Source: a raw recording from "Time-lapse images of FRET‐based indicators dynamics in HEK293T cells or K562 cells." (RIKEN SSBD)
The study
Clustered protocadherins are cell-surface adhesion proteins involved in neuronal self-recognition. The authors put a FRET donor or acceptor in the ectodomain of mouse protocadherins and test binding between cells. The collection compares original with optimized linkers, and matched with mismatched protocadherin pairs.

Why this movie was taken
It is one of several recordings of the matched γB2 + γB2 pair with optimized linkers. Two separately transfected live human HEK293T populations were mixed and imaged 24 h later: one expresses γB2 with mTurquoise2 in EC1 (donor), the other γB2 with Venus in EC5 (acceptor); both lack the intracellular domain. Top, cyan: donor, 405 nm excitation. Bottom, yellow: acceptor excited directly at 515 nm, not a FRET channel. Both panels show the same 27.6 x 7.2 µm field (0.046 µm per pixel), one confocal plane, 60x. There are 60 frames, about 1.05 s apart, 0 to 61.7 s. Between frames 10 (9.3 s) and 11 (10.4 s), a full-power 515 nm pulse was aimed at an undrawn 2.8 µm circle, about 68% from left and 50% from top, to bleach Venus. If FRET occurs there, losing acceptor should brighten the donor. Lightly smoothed, fixed contrast per channel, no drift or fading correction; brightest pixels in both channels saturate. Temperature unknown.

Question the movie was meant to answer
Do donor and acceptor signals at the contact change after the pulse and, if so, where, when and for how long?

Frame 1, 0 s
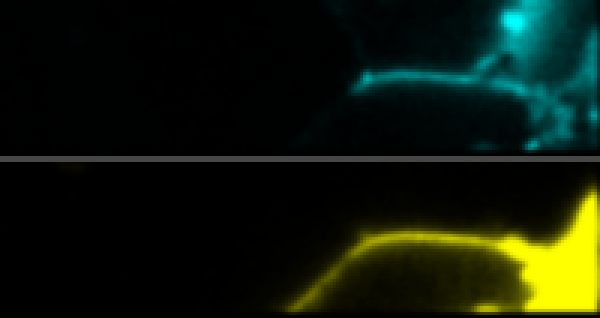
Two HEK293T cells are holding onto each other through γB2 protocadherin. In structural work on clustered protocadherins, molecules on opposing membranes pair head to tail through EC1-EC4, so EC1 of one lies near EC4 of its partner. That should bring mTurquoise2 in EC1 close to Venus in EC5 across the junction, where excited donor can pass energy to acceptor. Without intracellular domains, the proteins should report mainly ectodomain adhesion.

The pair is in its pre-bleach state, with an established contact. The donor cell lies above and the acceptor cell below, and both proteins trace the same smooth, gently arched border. Donor γB2 is much stronger there than on its cell's barely visible free membrane, as expected if trans binding traps diffusing molecules. Venus-γB2 also continues down the acceptor cell's free edge, more weakly, so some is probably unpaired. At the right the donor membrane looks folded or internalised, and the donor cell has a bright, probably intracellular pool; Venus is saturated there, so small changes would be hidden.

Overlap shows shared location, not FRET. The pulse will destroy Venus on a central stretch of this border: if donors there are quenched by bound partners, they should brighten as Venus dims, and the recovery will reflect how readily γB2 exchanges.

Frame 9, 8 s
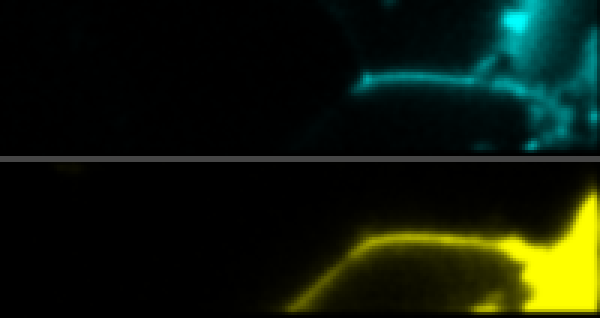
The junction holds its position through the pre-bleach baseline: γB2 on both cells traces the same arched border. Venus there fades steadily by about 6%, probably from routine imaging, while the donor stays level within a few percent. This steadiness fits an established adhesion, though it cannot show whether individual molecules stay bound, since balanced exchange would look the same. Imaging is also unquenching the donor very little, so a sudden change after the pulse could be credited to it.

The clearest movement is inside the acceptor cell. A faint Venus-bearing arm joins a Venus-rich body near the edge of the field to the folded contact from the start; in the last few seconds this arm brightens and lifts, so it is not newly reaching the fold. It is probably a tubular transport or endocytic compartment moving through the plane, and is not evidence of junction remodelling.

The donor channel faintly follows that body and the acceptor cell's free edge. Venus bleed-through probably contributes, and at the contact it would partly mask donor brightening. Yet the body gives two to three times more donor-channel signal per Venus than the free edge, so something else, such as out-of-focus donor or transferred donor protein, may add to it.

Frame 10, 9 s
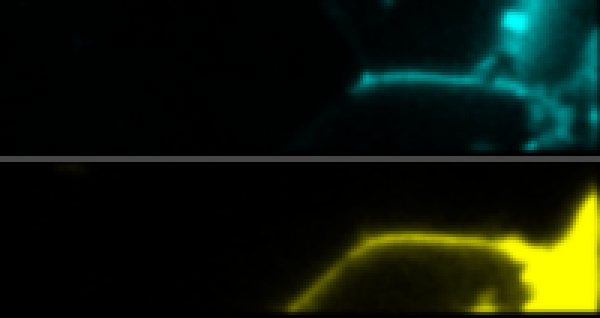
The junction is unchanged in this last frame before the pulse: γB2 from both cells still follows the same arched border, and neither mTurquoise2 nor Venus shifts beyond flicker. This is the reference for the bleach. With the contact this steady, an abrupt Venus loss paired with donor gain on the targeted stretch would be hard to put down to membrane movement or slow turnover.

Only the Venus-rich body inside the acceptor cell changes. Its arm swings away from the folded contact and now stands nearly upright on the body. A compartment wobbling, or passing in and out of the confocal plane, explains this as well as transport does. The faint donor-channel patch stays with the body, which shows that both signals belong to one compartment but does not decide between bleed-through and transferred donor protein.

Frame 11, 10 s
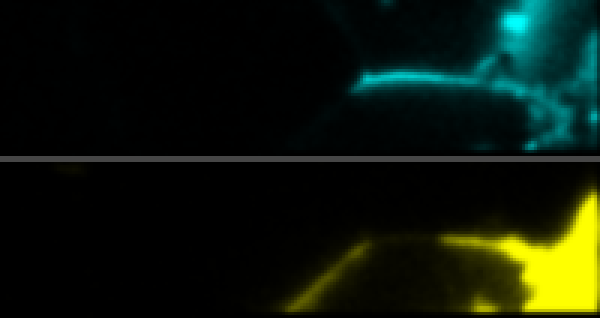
The pulse has destroyed Venus along about 3 µm of the contact, and mTurquoise2 brightens abruptly by about half on that same stretch. This is what FRET across the junction predicts: donors on one cell were passing energy to Venus on the other and, with those acceptors gone, emit it themselves. If nothing else contributes, roughly a third of the donor's emission was being lost. The γB2 ectodomains must therefore lie within nanometres of each other, as matched trans pairing would place them.

Toward the fold, Venus loss tapers off over about 2 µm and the donor gain tapers with it, until contact that keeps more than four fifths of its Venus shows almost none. The border has not moved, which argues against a focus or membrane shift. Losing Venus bleed-through would dim the donor channel, so it cannot explain the gain. In acceptor-bleaching tests, pulses like this can also make YFP emit cyan or brighten the cyan donor itself (PMC3072413). In two sister recordings of a mismatched pair, though, a similar Venus loss raised the donor by only 1-2%, so those artefacts, or crowding alone, are unlikely to account for it.

The graded ends largely reflect the bleaching beam, so this first frame cannot yet tell how fast Venus-γB2 diffuses.

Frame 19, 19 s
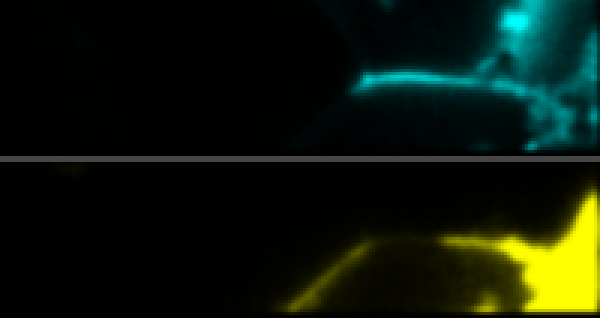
The bleached stretch of junction stays almost empty of fluorescent Venus for the next 8 s, and mTurquoise2 there stays about half brighter than before the pulse. Donor γB2 therefore still seems to face partners whose fluorophores are dead, with few fresh acceptors arriving to restore quenching. The lasting gain argues against a brief pulse artefact.

The gap keeps its position and width, and its fold-side end is no softer than just after the pulse. A freely diffusing membrane protein, at a typical 0.1 µm²/s or more, should spread over a micrometre or more in this time and visibly blunt that end. Venus-γB2 is therefore probably restrained, by trans pairing and perhaps by cis assembly; γB4 lacking its intracellular domain forms an ordered zigzag array between HEK293 cells (PMC11830823). With that domain absent here too, cytoplasmic-tail anchoring is an unlikely cause.

Inside the acceptor cell, the Venus-rich compartment loses its arm and later regains a short one, and no delivery to the junction is visible.

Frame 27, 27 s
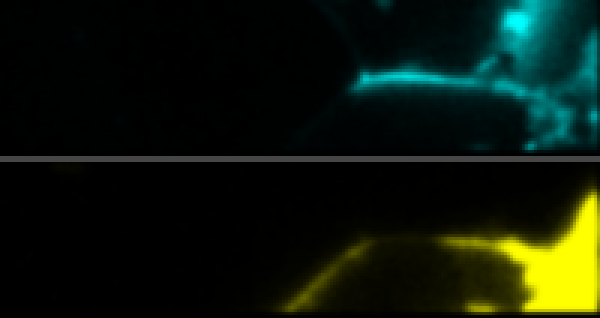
The bleached stretch stays unquenched: Venus-γB2 has hardly refilled it 17 s after the pulse, and mTurquoise2 there remains bright. This strengthens the case for γB2 being held at the contact. Surviving Venus on both flanks is slightly dimmer, but the acceptor cell's free edge dims too and the gap's ends stay in place, so imaging bleaching explains this better than diffusion into the gap.

The new event is in the donor cell, where a small γB2-bearing bump appears at the fold-side end of the bleached stretch at about 20-21 s. It runs about 2.5 µm along the border away from the fold in roughly 4 s, fastest at 22-24 s, and at 25 s it stands clear as a separate spot about 0.8 µm inside the cell. It then turns back, and by 27 s it has come almost a micrometre toward the fold and merges with the border again. A spot that lifts off and returns is probably a vesicle moving beside the membrane rather than a ruffle; neither fusion nor budding is resolved. When it overlaps the border it could add local donor brightness unrelated to FRET.

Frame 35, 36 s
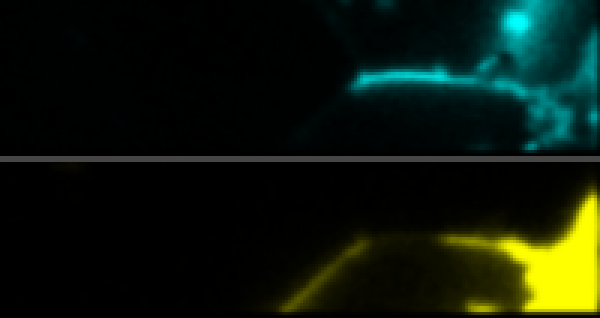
The bleached stretch is still unquenched about 25 s after the pulse: Venus-γB2 has barely refilled it, and mTurquoise2 stays bright up to the surviving Venus on the fold side. That Venus remains slightly dimmed, as does the free edge, but the fold-side end of the gap has not shifted. Very slow exchange therefore remains the best reading, with γB2 probably held in trans and cis assemblies. At the gap's other end both cells' free membranes creep outward by about 0.2-0.3 µm between 20 and 36 s and the tip of the contact moves with them, while the fold stays still, so the cells are shifting slightly without dragging the bleached stretch along.

The donor cell's γB2-bearing vesicle continues its return, sliding about 1.3 µm along the border toward the fold between 27 and 31 s, then lingering near the end of the bleached stretch, close to where it first appeared. Back-and-forth travel at roughly 0.3-0.5 µm/s fits a motor-driven vesicle beside the membrane. Stopping at the bleach boundary may be coincidence. Its own γB2 probably adds to the brightness there, so that bright spot should not be read as extra FRET loss.

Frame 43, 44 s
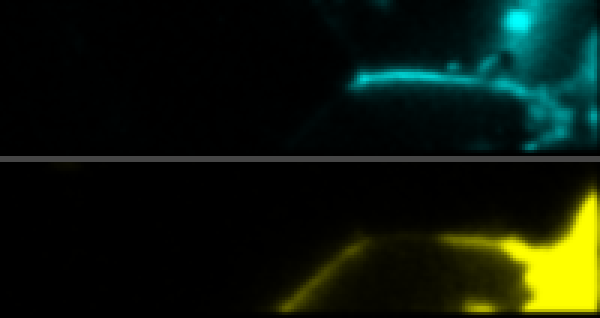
The donor cell's γB2-bearing vesicle comes away from the junction. Between 36 and 37 s it becomes a separate spot about half a micrometre inside the donor cell and roughly 0.4 µm nearer the fold. It dims and drifts a little further that way by 41 s, then is clearer and slightly back by 43-44 s, probably after shifting partly out of the confocal plane. Because it had already travelled along the border, it may simply have left its track there; endocytic budding is possible but unproven.

Its departure clears up the FRET reading: mTurquoise2 is still about half brighter along the bleached stretch and still falls off about where surviving Venus begins, so the vesicle did not create that step. About 34 s after the pulse, Venus-γB2 has scarcely refilled the gap and donors remain unquenched, so acceptor γB2 exchange at this contact stays very slow. Surviving Venus goes on fading a little on the free edge and the fold side alike, as expected from imaging rather than from loss into the gap.

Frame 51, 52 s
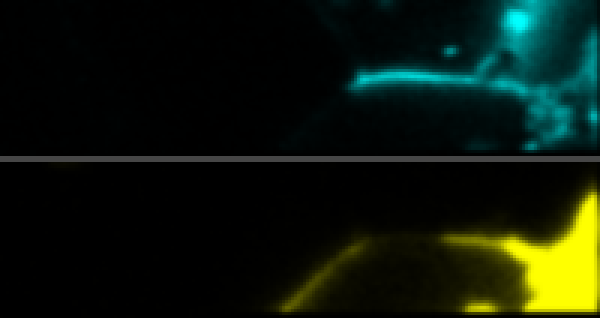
The donor cell carries the γB2-bearing vesicle deeper into its cytoplasm, so it has truly left the junction rather than lying against the membrane. Its separation from the border grows from about half a micrometre to a little over one. Most of that comes in a quick step at 45-48 s, followed by a pause until 51 s and then another inward shift. This stop-and-go travel fits intermittent motor transport, though confined diffusion could look similar over so short a path. The direction suits an endocytic carrier, but budding was not resolved and its γB2 need not come from this contact. It shows no Venus, though bleached Venus would be invisible.

At the contact, Venus-γB2 has scarcely refilled the gap 42 s after the pulse, and mTurquoise2 stays bright along it, so donors remain unquenched. The persistent gap shows directly that acceptor γB2 exchanges slowly. Donor exchange is untested, because donors swapping places would face the same bleached partners.

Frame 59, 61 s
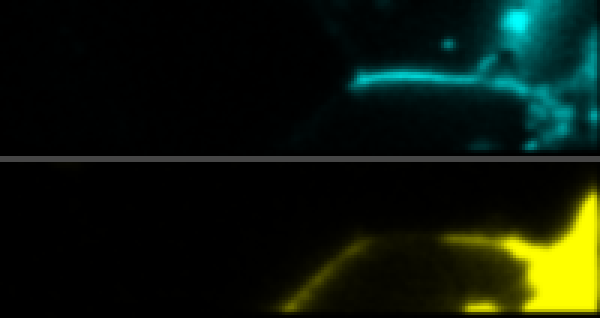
The junction is still unquenched about 50 s after the pulse. Venus-γB2 has scarcely refilled the roughly 3 µm gap, whose fold-side end has hardly moved or softened, and mTurquoise2 remains about half brighter along it. If Venus-γB2 has spread less than about half a micrometre, its effective diffusion is at most a few thousandths of a µm²/s, far below that of a typical free membrane protein. Probably most acceptor γB2 is held by trans pairing and cis assembly. The donor gain appeared with the pulse, stayed local and has lasted, as expected for FRET across matched γB2. A held cyan product of Venus is an unlikely alternative, because in sister recordings of a mismatched pair the donor did not gain and slowly dimmed.

The donor cell's γB2-bearing vesicle pauses until about 56 s, moves some 0.3 µm further inward by 60 s, then pauses again about 1.6 µm from the border. This continued stop-and-go travel favours intermittent motor transport, but its origin remains unproven.

In the acceptor cell, the Venus-rich compartment brightens by roughly a sixth over these seconds although Venus is fading elsewhere, and its donor-channel signal rises with it. It is probably gaining cargo or moving further into the plane.

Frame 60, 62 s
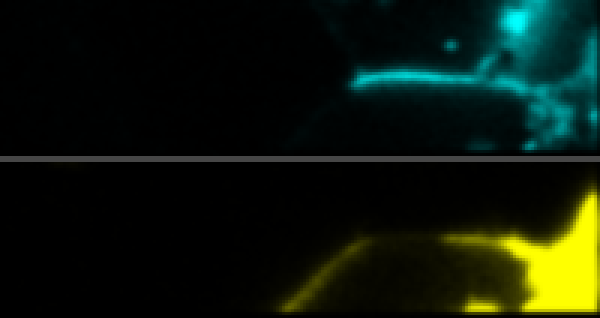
The junction does not visibly change in this final second of the recording. The bleached stretch still lacks fluorescent Venus-γB2 about 51 s after the pulse, and mTurquoise2 there stays bright. The gap is not empty for want of nearby protein: Venus-γB2 remains visible on the acceptor cell's free edge at one end and on the surviving contact at the other. Probably bleached γB2 still occupies the donor cell's binding partners, leaving newcomers little to bind, although the free-edge pool may itself be slow.

The donor cell's γB2-bearing vesicle shifts only about 0.1 µm toward the fold and stays roughly 1.6 µm from the border. That is no more than a local wobble, consistent with its latest pause.

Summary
Two HEK293T cells adhere through γB2 ectodomains, and the pairing brings mTurquoise2 on one cell close to Venus on the other. From 0 to 9.3 s, both proteins marked the same steady border, with donor γB2 strongly enriched there compared with its cell's free membrane. By 10.4 s the pulse had removed Venus from about 3 µm of contact, and mTurquoise2 had brightened by about half on that stretch. This fits donors losing nearby acceptors. Venus-γB2 scarcely refilled the gap by 62 s, although unbleached protein remained at both ends, and the donor stayed bright. Surviving Venus faded slowly on the contact and free edge alike, as expected from imaging. Acceptor γB2 therefore exchanges very slowly, probably because trans pairing and cis assembly hold it; the missing intracellular domain makes tail anchoring unlikely.

In the donor cell, a γB2-bearing bump appeared beside the contact at about 20-21 s and ran about 2.5 µm away from the fold, standing clear as a separate spot at 25 s. It returned to the fold-side end of the bleached stretch by 31 s, left the border as a probable vesicle at 36-37 s, and moved stepwise to about 1.6 µm inside by 60 s. Both cells' free membranes crept outward by a few tenths of a micrometre, mostly after 20 s for the acceptor cell, while the fold stayed still. In the acceptor cell, a Venus-rich compartment changed shape and brightened by about half after 27 s.

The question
Yes: both signals change at the targeted contact. Between frames 10 (9.3 s) and 11 (10.4 s), Venus falls by nearly 90% over about 3 µm and mTurquoise2 rises by about 50% along the same stretch, complete in that one frame. Toward the fold both changes taper off together, and contact that keeps most of its Venus shows almost no donor gain. Both changes last to the final frame at 61.7 s, about 51 s after the pulse, with little Venus recovery.

The movie answers where, when and for how long clearly within its one-minute limit. Alone it supports FRET only partly, but sister recordings help: in two mismatched pairs (γB2γA3 chimera with γB2) a similar Venus loss raised the donor by 1-2%, while two other matched γB2 contacts gained about 27% and 53%. Photoconverted Venus, donor photoactivation or crowding alone are therefore unlikely. The apparent efficiency is about one third, uncorrected for background or bleed-through.

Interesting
1. Venus-γB2 keeps its gap for 51 s without its intracellular domain. Ectodomain assembly alone may nearly immobilise it; γB4 lacking that domain forms ordered zigzag arrays between HEK293 cells (PMC11830823). Slow exchange is clear, but the cause is only probable. Bleach contact and free membrane separately, compare cis-interface and trans-binding mutants, and bleach the donor to test its exchange.

2. A γB2-bearing vesicle shuttles beside the contact, then moves inward (20-60 s). It could be an endocytic carrier removing adhesion protein without the cytoplasmic signals that send γA3 to endolysosomes (PMC4660814). I am fairly sure it is a vesicle, but unsure of its origin because budding was not resolved. Label surface γB2 beforehand, image in 3D, and inhibit dynamin or depolymerise microtubules.

3. The donor channel follows the acceptor cell's Venus-rich compartment, with two to three times more signal per Venus than at the free edge. Bleed-through alone therefore does not explain it; out-of-focus donor from the nearby fold could, or the acceptor cell could be engulfing partner γB2 with its own. Confidence in transfer is low. Image acceptor-only cells with identical settings, then repeat with a spectrally distant tag on donor γB2.

